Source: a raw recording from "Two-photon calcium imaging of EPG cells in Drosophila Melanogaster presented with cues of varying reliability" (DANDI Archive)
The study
The authors image EPG neurons, the head-direction (compass) cells of the Drosophila central complex, while flies get direction cues of varying reliability (a bright stripe, wind or both). It asks how cue reliability shapes the head-direction signal and how cues are combined and learned.

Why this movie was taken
It is one of many recordings in the collection, not chosen for what it shows. A head-fixed adult female (fly 68, 60D05/GCaMP7f) walks on an air-supported ball while a bright stripe rotates around her in open loop, regardless of her turns; its speed, direction and position are not in the file. GCaMP7f brightens with calcium, a proxy for activity. The protocerebral bridge, a row of glomeruli in which each half maps the full circle of directions, runs across the frame. Top: fluorescence, mean of 12 planes. Bottom: same view, rise above each pixel's 20th percentile; leftover brain movement also shows there. 138 frames, 0 to 29.88 s, about 0.22 s apart, two volumes averaged per frame, motion-corrected in plane, smoothed. Depth is lost; the view may be rotated or mirrored; scale not recorded. Ball heading: some turning in the first 3 s, nearly constant until about 18 s, then more turning.

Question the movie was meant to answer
Where in the bridge is EPG activity, and does it change over time while the stripe rotates and the fly turns or stays still?

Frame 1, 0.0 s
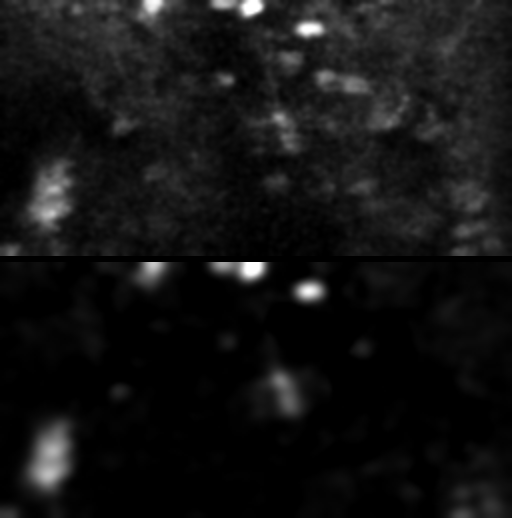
The EPG neurons form the fly's compass. Each receives input in one wedge of the ellipsoid body (not in view) and sends an axon to one glomerulus of the bridge. In other work, recurrent excitation and broad inhibition, partly through Δ7 neurons in the bridge, keep a single bump of activity on the ring, which appears as two copies, one per bridge half. Turning signals shift the bump through PEN neurons, and visual ring neurons tie it to landmarks through plastic inhibitory synapses. Here the stripe rotates regardless of her turns, so visual and self-motion cues can disagree; the bump may follow the stripe, follow her turning, or drift.

At the start, EPG calcium is already concentrated in two places: strongly in glomeruli at the outer end of one half, and more weakly near the midline, with most of the bridge between them quiet. That spacing fits two copies of one bump, since an outermost glomerulus and the innermost one across the midline represent similar directions. A faint signal near the opposite outer end lies beyond the last clear glomerulus, so it cannot be counted as bump activity wrapping around. The compact bright bodies along the top edge are probably EPG somata in the overlying cell-body layer. One frame cannot tell which cue holds the bump here.

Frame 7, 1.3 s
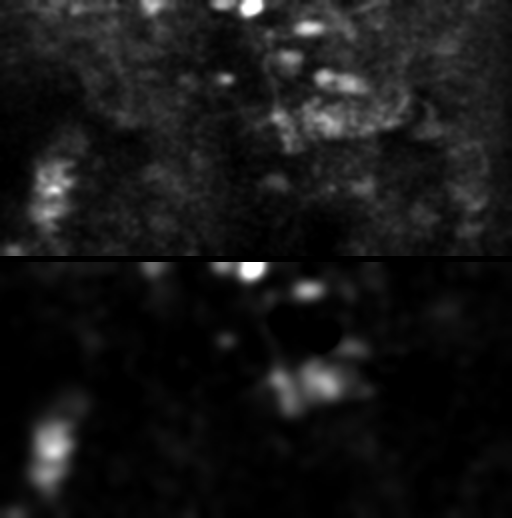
The bump is beginning to move along the ring, with both copies shifting the same way across the bridge. EPG axons in the glomerulus next to the innermost active one brighten gradually from about 0.2 s and most clearly by 1.3 s, when they outshine the midline site. In the other half, calcium weakens at the outermost tip while the inner part of that site stays bright, and a faint signal appears in the next glomerulus inward by 1.3 s. These matched shifts, outward in one half and inward in the other, support the earlier reading of two copies of one bump.

The midline glomerulus stays active, so the bump is spreading into a neighbouring direction more than jumping; slow GCaMP7f decay may add to the overlap. The faint signal beyond the far end is gone by 0.2 s, and the outline of that arm changes at the same moment, so it was probably brain movement. PEN input from her turning, the rotating stripe or both could drive the shift.

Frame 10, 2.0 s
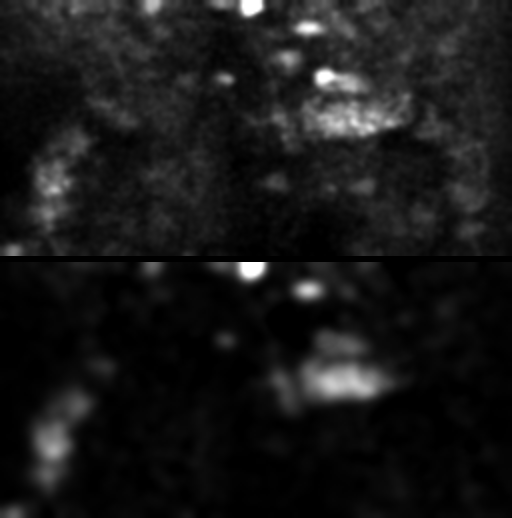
The bump keeps moving along the ring, and now leaves its old position as well as entering a new one. In the half where the midline glomerulus was active, EPG calcium there fades steadily from 1.5 s, while the next region outward brightens from 1.5 s and slightly exceeds its inner neighbour by 2.0 s. In the other half, the outer-end site dims as the region just inward brightens, with a fainter spot further inward at 2.0 s. This weakens the idea of simple broadening: activity is being handed from one set of EPG neurons to the next, probably as shifted excitation recruits the leading side and shared inhibition suppresses the trailing side. Slow calcium decay probably leaves a tail behind.

The ball turns by about 36° between 1 and 2 s, so the handover fits PEN-driven rotation, but a rotating stripe could do the same. Bodies just above the bridge also brighten, perhaps EPG somata, though slight movement in depth could contribute.

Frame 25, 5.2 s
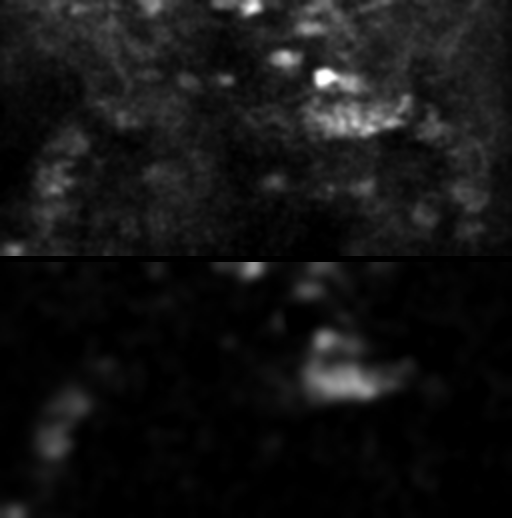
The bump reverses briefly, then moves forward again. From 2.2 s, and most strongly at 2.4 s, EPG calcium falls in the newly recruited outer region of the half with the midline site and rises at the midline, while the outermost tip of the other half brightens again. Both copies have stepped back together, so the handover seen at 2.0 s was not yet lasting. Activity stays near there through 3.5 s; then from about 4.1 s the outer region refills, the midline site fades almost completely, and the opposite copy loses its tip, leaving two dimmer glomeruli nearly equal.

The ball turns back by about 30° between 2 and 3 s, undoing most of the turn that accompanied the forward step, so PEN input probably drove this reversal. The second advance comes when ball heading is nearly constant, making self-turning a poor explanation; the stripe pulling the bump through visual ring neurons, or drift, is more likely. The copy at the outer end also weakens overall. In other work, bump amplitude falls with slower turning (PMC9729112, PMC5440168), but the uneven dimming could also reflect differences between glomeruli or movement in depth.

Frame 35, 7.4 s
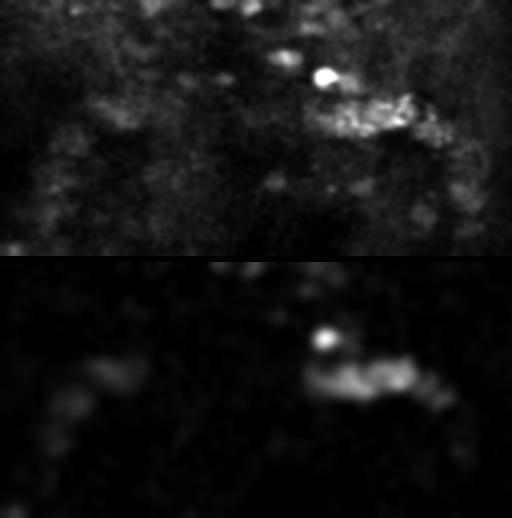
The bump keeps travelling the same way along the ring, slowly at first and then more clearly. In the half where it began near the midline, EPG calcium builds gradually in the outer part of the active stretch from 5.7 s. By 7.4 s that part matches or exceeds its inner neighbour, the next glomerulus outward has lit up, and the innermost edge has dimmed. In the other half the outer glomeruli fade while the next region inward brightens, becoming the copy's strongest part by 7.4 s.

A faint, flickering signal also appears at the far end of the outer arm from about 5.7 s, strongest near 6.5 s. It is well separated from the bump, so it is not the bump's leading edge; its cause is unclear.

Ball heading is nearly constant here, so PEN turning input is an unlikely driver; this sustained movement in one direction fits the rotating stripe pulling the bump through visual ring neurons, though drift remains possible without the stripe's position. Both copies are broad and one is dim, perhaps because calcium lingers in trailing neurons or because the bump is weaker when she is not turning. The body above the bridge brightens by 6.3 s and stays bright, probably the soma of a recruited EPG neuron.

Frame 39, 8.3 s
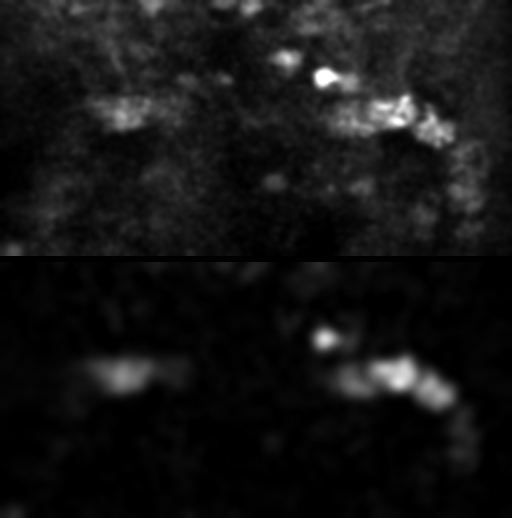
The bump advances faster and becomes more compact, with both copies still moving the same way along the ring. In the half where it began near the midline, EPG calcium drains from the innermost active stretch while the middle glomerulus strengthens, and the next one outward rises sharply between 7.9 and 8.1 s. A faint signal now reaches further along the outer arm. In the other half, the outer glomeruli fall nearly silent as activity gathers in the region further inward, with a faint signal beyond it toward the midline by 8.3 s.

The leading neurons gain as the trailing ones lose, as expected if visual drive recruits the next directions while shared inhibition silences the old ones. Ball heading is still nearly constant, so the stripe remains the likelier driver, though unproven. The dim copy's recovery weakens my suggestion that lack of turning alone kept the bump weak. The probable soma dims slightly, as a trailing neuron's would.

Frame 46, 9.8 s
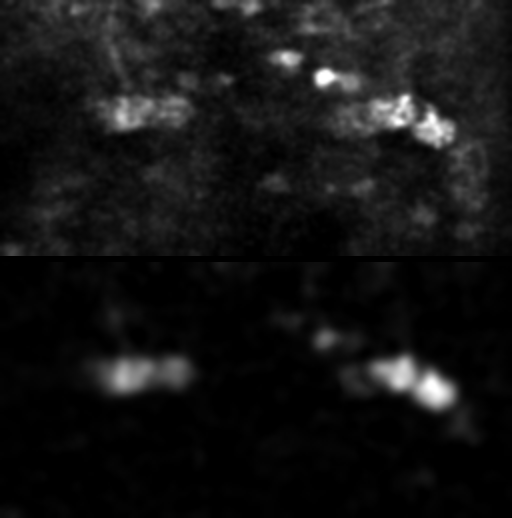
The bump advances by about one more glomerulus and then slows, with both copies still moving the same way along the ring. In the half where it began near the midline, EPG calcium climbs in the outer neighbour from 8.5 s, overtaking the middle glomerulus by about 9.4 s, while the innermost trailing glomerulus drains away. In the other half, the next region toward the midline brightens from about 8.9 s and keeps climbing through 9.8 s, but stays dimmer than its outer neighbour. From 9.4 s the other changes are small.

Each copy now rests mainly on two adjacent glomeruli, a direction probably encoded between them. Ball heading is nearly constant, so the stripe remains the likelier driver; the slowing could reflect the stripe itself or a bump only loosely held by it. Of the faint signal along the outer arm at 8.3 s, the far end falls silent by 9.4 s while the stretch next to the peak stays faintly active, so only that nearer stretch may be early recruitment. The probable soma fades along with the trailing glomerulus, which strengthens its reading as a trailing EPG neuron.

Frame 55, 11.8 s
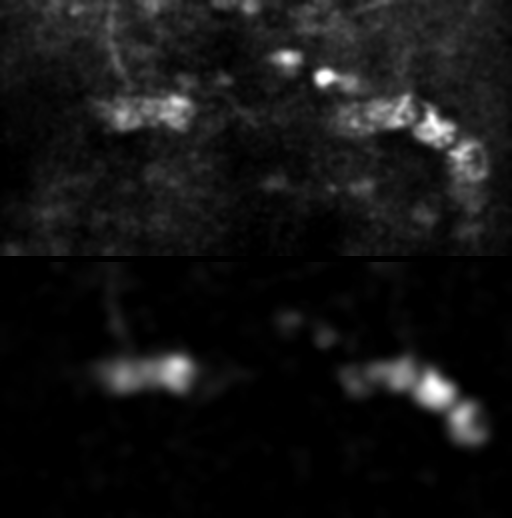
The bump moves on again after its brief pause, slowly and in the same direction in both copies. In the half where it began near the midline, EPG axons in the next glomerulus down the outer arm brighten gradually from about 10.0 s and strongly from 10.9 s, while the trailing neighbour of the peak dims. The peak itself stays put, so the represented direction has probably shifted by less than a full glomerulus. In the other half, the glomerulus nearer the midline overtakes its outer neighbour at about 10.9 s, and only a trace appears beyond it by 11.8 s.

With ball heading nearly constant, this resumption favours the stripe over self-turning, though drift is not excluded. The innermost trailing glomerulus keeps a weak signal, so its suppression is incomplete. The probable trailing soma keeps fading while a second body beside it brightens slightly, perhaps the soma of a newly recruited EPG neuron.

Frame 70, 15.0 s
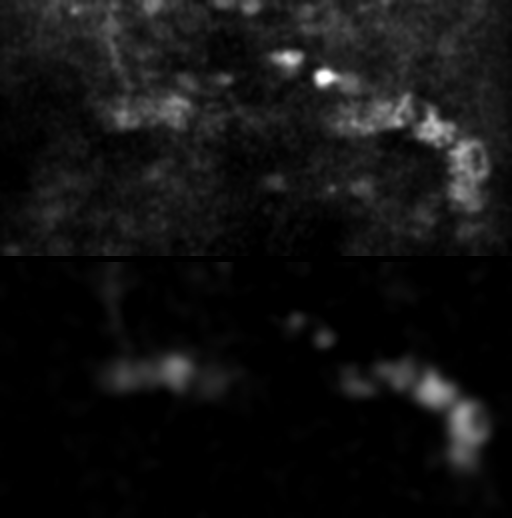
The bump creeps onward in the same direction while losing strength. In the half where it began near the midline, EPG calcium in the outer-arm glomerulus rises to match the former peak by 12.9 s. The next glomerulus outward is only faintly active at 14.0 s but clearly recruited by 15.0 s, as the former peak dims. In the other half, the trailing outer glomerulus fades and a weak signal spreads toward the midline, though the strongest site does not move.

Both peaks dim, most noticeably between 14.4 and 15.0 s, so activity is spread over more glomeruli at lower amplitude. Since the leading glomerulus brightens meanwhile, simple movement out of focus is a poor explanation for all of it. With ball heading still nearly constant, the stripe probably pulls the bump forward but holds it loosely, perhaps because visual input and the ring's own persistence favour slightly different directions. A drop in arousal or drive while she is not turning could also weaken it.

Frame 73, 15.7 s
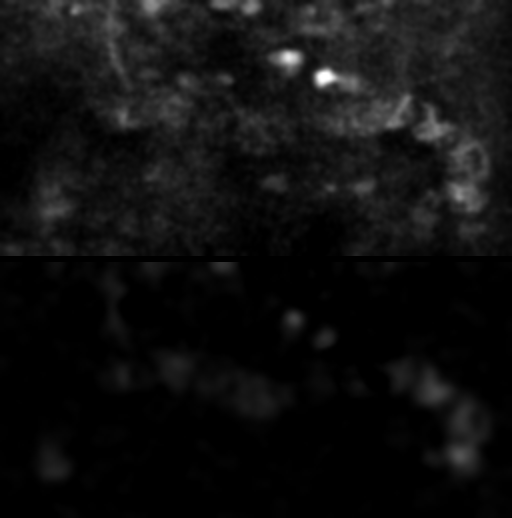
The bump weakens sharply across the whole compass while its remaining activity shifts forward. EPG calcium falls modestly by 15.3 s, then steeply by 15.5 s and further by 15.7 s, in both copies. In the half where the bump began near the midline, the outermost active glomerulus holds up best and becomes roughly equal to or stronger than the former peak. In the other half, the strongest site fades as a weak signal emerges next to the midline from 15.5 s, and at 15.7 s another appears at the far outer end. That pairing fits the map's wrap-around, with the next directions starting to activate.

Falling recurrent excitation or general drive could lower both copies together, leaving the heading signal faint and broad. The probable somata change much less than the bridge, and new sites appear, so simple loss of focus is unlikely, though brain movement could contribute. Ball heading is nearly constant, so the stripe or a weakly held, drifting bump fits better than self-turning.

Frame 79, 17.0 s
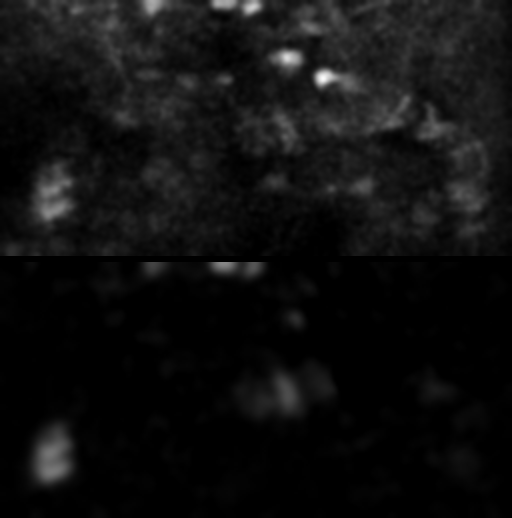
The bump wraps around the compass map and reforms near where it began, so over about 17 s it has made nearly a full circuit of headings. EPG calcium at the far outer end of the half opposite the fading arm rises steeply by 15.9 s, then more gradually, spreading one step inward by 16.8 to 17.0 s. Near the midline, activity builds more weakly and shifts across it, with the innermost strip strongest by 17.0 s and a faint neighbour beyond. The old outer arm fades steadily to a trace.

The dip at 15.7 s now looks partly like this handover, as new neurons were recruited before the old ones fell silent, rather than lasting weakening. Probable somata along the top edge brighten while those above the bridge dim, consistent with different EPG neurons taking over.

Such a long one-way journey with ball heading almost constant for most of it makes random drift less likely and favours the rotating stripe, though its position remains unknown.

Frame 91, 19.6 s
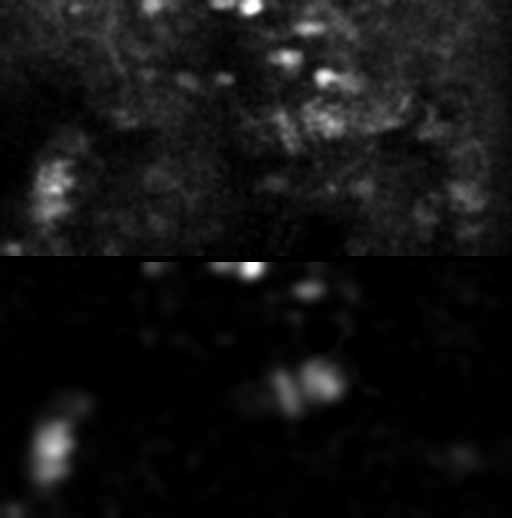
The bump completes its circuit and starts a second lap in the same direction, regaining strength. In the half whose innermost strip led at 17.0 s, EPG calcium in the next glomerulus outward builds gently to 17.9 s, jumps by 18.3 s and outshines the strip by 18.5 to 18.8 s, while a faint signal lingers just across the midline. At the opposite outer end, activity shifts toward the inner part of the site, and a weak signal in the next region inward strengthens by 18.8 s. This resembles the first handover near 1.3 s, so similar directions are again recruiting the same neurons.

The early rise comes while heading is nearly constant, favouring the stripe. Turning resumes only weakly at 18 to 19 s, about 5° in the sense opposite to the turn that went with the forward step at 1 to 2 s, so PEN input is a poor explanation for the faster step at 18.3 s; a larger turn follows only after 19 s. Activity extends further outward at 18.3 and 19.0 to 19.2 s but retracts each time, perhaps brief bump wobble, not lasting recruitment. A faint signal also flickers at the far outer end around 19.4 s, well away from the bump, as it did near 6.5 s. Two probable somata brighten alongside, consistent with newly recruited EPG neurons.

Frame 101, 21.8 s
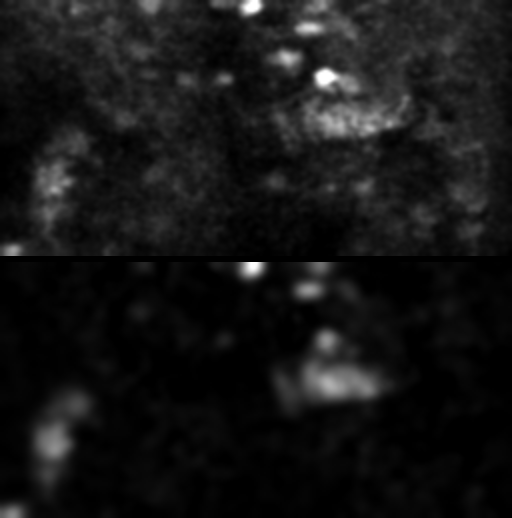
The bump moves further into its second lap, advancing in two steps with a hold between them. In the half with the leading midline copy, EPG axons in the next glomerulus outward light up by 20.1 s and, unlike the brief extensions at 18.3 and 19.2 s, stay active. They fluctuate with little net change until 21.4 s, then by 21.8 s nearly match their inner neighbour, while the innermost strip has dimmed overall. In the other half, the outermost tip weakens and the region just inward strengthens, so both copies again shift together. Each is now broad, with calcium spread over neighbouring directions and probably lingering in trailing neurons.

She turns by roughly 44° between 20 and 22 s, in the same sense as the turn that went with the bump's forward step at 1 to 2 s. The bump nevertheless holds for most of that time, which suggests her turning has only a weak grip on it here, although PEN input could still contribute to the second step. A body above the bridge brightens from about 20.3 s, much as one did at a similar bump position on the first lap. That repeat strengthens its reading as an EPG soma tuned to these directions, although it lies close to the active axons.

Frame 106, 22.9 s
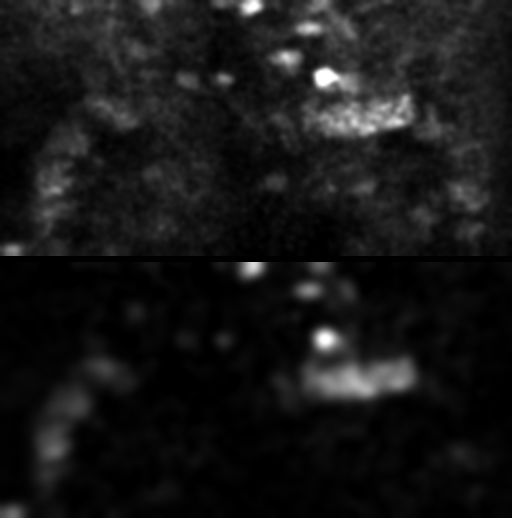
The bump advances by about another glomerulus in the same direction, recruiting its leading side before the trailing side gives way. In the half with the midline copy, EPG axons in the next glomerulus outward fill steadily from 22.0 s and nearly match their inner neighbours by 22.9 s, while the innermost strip holds until 22.7 s and then fades. In the other half, a new region toward the midline emerges weakly from about 22.5 s and is clear by 22.9 s, as the outer site dims.

That copy now spreads dimly over about three regions, so the represented direction is less sharply defined. Lingering calcium probably contributes, but imperfect agreement between turning and stripe input could also broaden the bump; the frames cannot say which.

The body above the bridge brightens steadily while the axons just beneath it barely change, making spillover from those axons less likely and strengthening its reading as an EPG soma.

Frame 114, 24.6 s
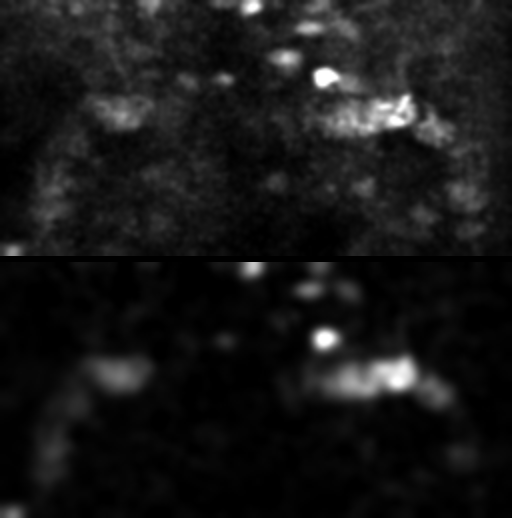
The bump steps back along the ring, then rebounds past its earlier position. By 23.6 to 23.8 s, EPG calcium falls in the outer part of the midline-side copy while its innermost strip brightens again. In the other half the newly recruited region toward the midline fades and the outer site strengthens. The advance I described at 22.9 s was therefore not yet lasting. The direction turns around by 24.0 s, and between 24.0 and 24.6 s the outer glomerulus becomes the peak and its outward neighbour lights up, while the opposite copy's peak moves inward.

Matched shifts in both halves make brain movement a poor main explanation. Near 2.6 s the bump stepped back as she turned back, but here the ball, recorded once a second, keeps turning the same way from 22 to 25 s, the sense that went with the forward step at 1 to 2 s. Recorded turning therefore does not explain this reversal, though a turn back shorter than a second could be missed; a brief wobble of a loosely held bump is as likely. The rebound fits the stripe, or the continuing turn, drawing the bump forward again. Both copies end more concentrated, as if competition now favours one direction. The probable soma above the bridge stays bright throughout, perhaps because its calcium changes more slowly than the axons'.

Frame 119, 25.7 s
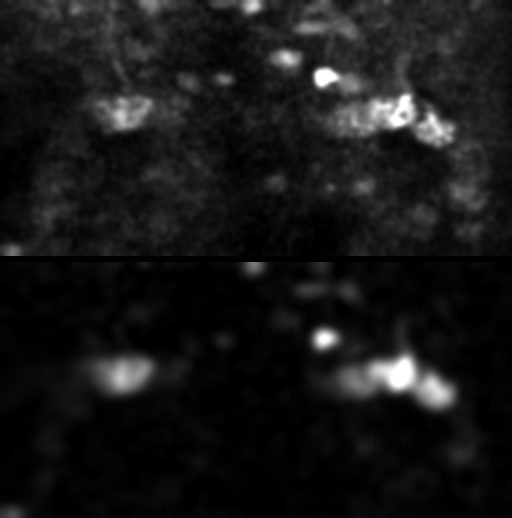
The bump carries its rebound forward and tightens, so this advance, unlike the one at 22.9 s, is holding. In the half with the midline-side copy, EPG calcium climbs in the outward neighbour of the peak, mostly by 25.3 s, pauses, then rises again by 25.7 s. The peak glomerulus stays strongest while the trailing stretch toward the midline fades. In the other half the outer arm falls nearly silent as the inner site strengthens, with a trace emerging beyond it toward the midline. Leading neurons again gain as trailing ones lose, probably through shifted excitation plus shared inhibition.

The pattern resembles that at about 8.3 to 8.5 s, one circuit of roughly 17 s earlier. On this lap she has turned by about 109° between 19 and 25 s, whereas on the first lap she held nearly still over the same stretch, yet the bump returns on much the same schedule. That suggests the stripe sets the pace and her turning adds little lasting displacement, though this is inference.

A thin process above the peak glomerulus also brightens, probably a neurite of the active EPG neurons. Probable somata along the top edge dim with the trailing axons.

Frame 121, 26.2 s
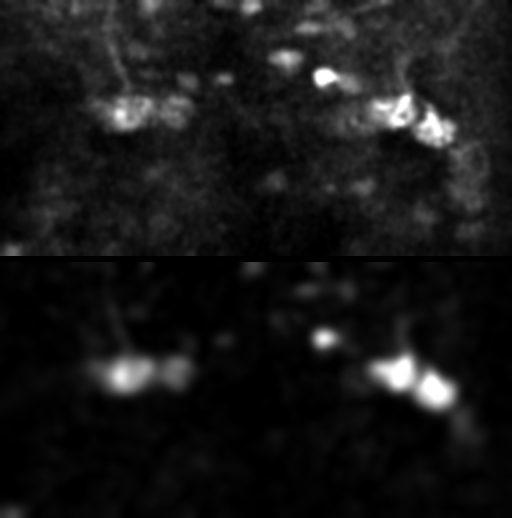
The bump advances by most of a glomerulus in half a second, and its trailing side switches off quickly. In the half with the midline-side copy, EPG calcium in the stretch toward the midline drops by 26.0 s and is nearly gone by 26.2 s, while the outward neighbour rises to match the peak, leaving two strong adjacent glomeruli and a faint signal beyond. In the other half, the region toward the midline appears at 26.0 s and is distinct by 26.2 s, though still weaker than its outer neighbour.

The trailing neurons were probably silenced by shared inhibition as the leading ones were excited. Such rapid clearing means slow GCaMP7f decay alone cannot explain the tails that lasted seconds earlier; those neurons were probably still firing weakly.

A similar two-glomerulus pattern appeared near 9.4 s, so the second lap still runs about 17 s behind the first. The ball now turns back by about 13° between 25 and 26 s, the sense that went with the reversal near 2.6 s, yet the bump moves forward, so self-turning is a poor driver of this step and the stripe is favoured. The probable soma above the bridge dims slightly, again as a trailing neuron's would.

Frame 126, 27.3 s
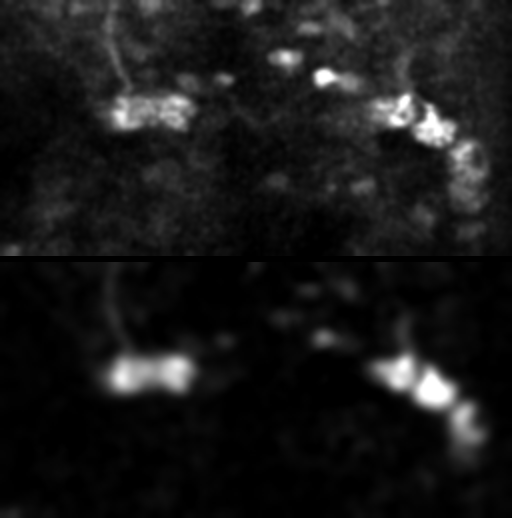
The bump advances smoothly in the same direction, now recruiting the outer arm again. In the half with the midline-side copy, EPG calcium in the next glomerulus down that arm builds gradually from 26.4 s and most clearly by 27.3 s. Its inner neighbour remains the peak, while the trailing glomerulus dims only modestly, so this copy spans three glomeruli. In the other half, the region nearer the midline nearly matches its outer neighbour by 26.8 s and slightly exceeds it by 27.3 s. Leading neurons are again recruited before trailing ones are fully suppressed.

The same arm began filling at about 10 to 10.9 s, so the second lap remains roughly 16 to 17 s behind the first. The ball turns only about 6° between 26 and 27 s, and in the sense opposite to the forward-associated turn at 1 to 2 s, so the stripe is the likelier driver.

The probable soma above the bridge dims steadily, as a trailing neuron's would. A thin process entering the other half's copy brightens, probably the neurite of newly active EPG neurons.

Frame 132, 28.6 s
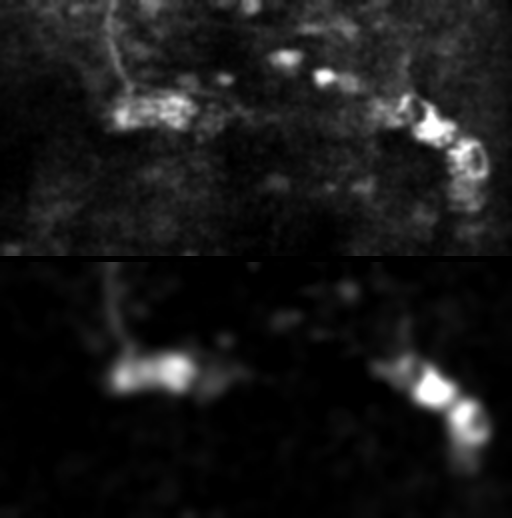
The bump glides on at a slow, even pace, shifting its weight by less than a glomerulus while its strongest site stays put. In the half with the midline-side copy, EPG axons in the outer-arm glomerulus brighten steadily, the trailing glomerulus loses more than half its signal just as gradually, and a faint signal reaches further down the arm by 28.6 s. In the other half, the inner site, already slightly ahead at 27.3 s, pulls clearly ahead of its outer neighbour by 27.7 s, and a weak new region toward the midline becomes distinct by 28.6 s. Recruitment and suppression now run in parallel, unlike the abrupt clearing at 26.2 s.

The first lap looked much like this near 12 to 13 s, a lag of about 16 s, which still favours stripe pacing; the ball heading is not recorded after 27 s, so her turning here is unknown.

The thin process above the trailing glomerulus stays bright until about 27.7 s and then fades only partly, later than the glomerulus itself, so it need not belong to those neurons. The probable soma's calcium rise also nearly disappears; its remaining brightness is mostly resting fluorescence.

